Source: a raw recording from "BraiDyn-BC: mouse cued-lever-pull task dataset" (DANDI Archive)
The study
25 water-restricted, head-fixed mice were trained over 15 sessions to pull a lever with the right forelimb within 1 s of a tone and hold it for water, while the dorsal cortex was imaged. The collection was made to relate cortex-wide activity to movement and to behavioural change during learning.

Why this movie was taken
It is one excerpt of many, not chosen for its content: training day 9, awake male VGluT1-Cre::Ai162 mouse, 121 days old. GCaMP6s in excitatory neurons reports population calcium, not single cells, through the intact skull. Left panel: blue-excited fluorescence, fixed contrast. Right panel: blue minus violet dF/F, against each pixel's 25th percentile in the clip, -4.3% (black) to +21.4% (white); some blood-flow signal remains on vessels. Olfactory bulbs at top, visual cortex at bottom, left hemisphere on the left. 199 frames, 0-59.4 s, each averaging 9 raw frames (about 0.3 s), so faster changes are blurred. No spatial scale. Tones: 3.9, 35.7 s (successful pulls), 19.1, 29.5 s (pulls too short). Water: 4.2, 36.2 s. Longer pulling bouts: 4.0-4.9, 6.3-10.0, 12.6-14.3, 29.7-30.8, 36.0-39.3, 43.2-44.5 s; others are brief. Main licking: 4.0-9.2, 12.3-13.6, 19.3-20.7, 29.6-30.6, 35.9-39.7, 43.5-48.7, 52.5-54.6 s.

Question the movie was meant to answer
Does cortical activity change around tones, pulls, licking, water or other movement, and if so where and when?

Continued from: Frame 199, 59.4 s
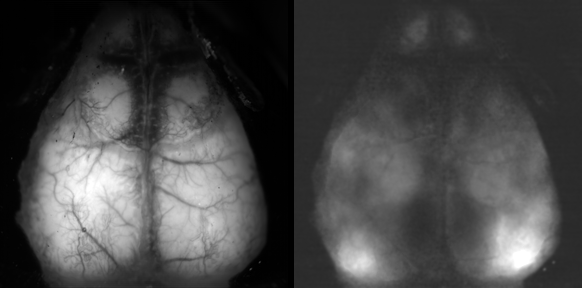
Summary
The dorsal cortex works as linked bilateral networks, whose excitatory activity GCaMP6s reports as population calcium. In this mouse it moved repeatedly between quiet, visual and movement-related states. Visual cortex was moderately active at 0.0 s, and before tones activity was already changing. With pulling and licking, a diffuse rise and a bright venous sinus (4.2, 19.5, 29.7, 36.0, 43.5 s) usually gave way to activity in lateral frontal and medial somatosensory cortex on both sides (5.4, 13.5, 20.4, 36.9, 43.8 s), probably combining motor drive with limb and orofacial feedback. The sinus flash probably marks blood leaving large veins at effort onset, as in running mice (PMC11931294). After movement, areas disengaged separately, and much of the cortex fell quiet (16.2, 22.8, 42.0 s). At 33.9 s both visual areas were deeply low; at 51.3 s anterolateral cortex was low while visual cortex stayed active. Visual–retrosplenial–frontal events began within a second before untoned pulls or licking (24.3–24.6, 52.2 s). By 59.4 s, after a brief pull, strong visual activity, greater on the right, accompanied active somatosensory cortex.

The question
Partly. Cortical activity clearly changes around pulling and licking, mainly in lateral frontal and medial somatosensory cortex on both sides, within about a second (4.2–5.4, 19.5–20.4, 36.0–36.9, 43.5–43.8 s). It did not need reward (19.8 s) or a tone (43.8 s). Licking without a recorded pull sustained it from 44.5 to 46.1 s, and at 52.5–53.7 s the medial somatosensory rise waited for the pull. No left forelimb focus dominated; in wheel-turning mice too, cortical activity before left and right responses to the same stimulus looked alike (PMC8324299). Tone and water responses cannot be isolated, because pulls and licks overlap them; lateral sensory patches preceded tones (3.9, 18.6, 29.4, 35.7 s). Large changes without a recorded pull or lick (1.8, 17.7, 33.9 s) and venous or movement signals limit attribution. Four tones in one animal cannot establish learning effects.

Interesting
First, strong visual activity joined different networks: medial posterior and frontal cortex at 24.6 and 52.2 s, but medial somatosensory cortex at 59.4 s. The visual lead also changed hemisphere. The head shifted slightly in the first two events, which preceded recorded actions, so a postural movement, gaze or arousal could select the partners. The patterns are clear, the cause uncertain; eye and body video, pupil tracking and recordings in darkness would test it.

Second, areas switched off in a partly repeated order. Medial somatosensory cortex outlasted frontal cortex after three movements (10.2–11.1, 15.0, 21.6–22.2 s) but not clearly after those ending near 31, 40 and 55 s; the olfactory bulbs were among the last to fade each time. Lever-release feedback, whisking or sniffing could do this. Confidence is moderate for the bulbs, low for the rest and for the cause; whisker, paw and breathing recordings could separate these.

Third, focal anterolateral troughs returned within a few seconds after most movements (15.9, 23.1, 27.3, 34.2, 42.0, 51.3, 56.7 s), often on both sides. Mouth or face cortex may lose drive or be inhibited; blood volume may contribute. Confidence is moderate that they recur, low about their cause. Mapping orofacial cortex, analysing violet frames separately and recording interneurons there would help.

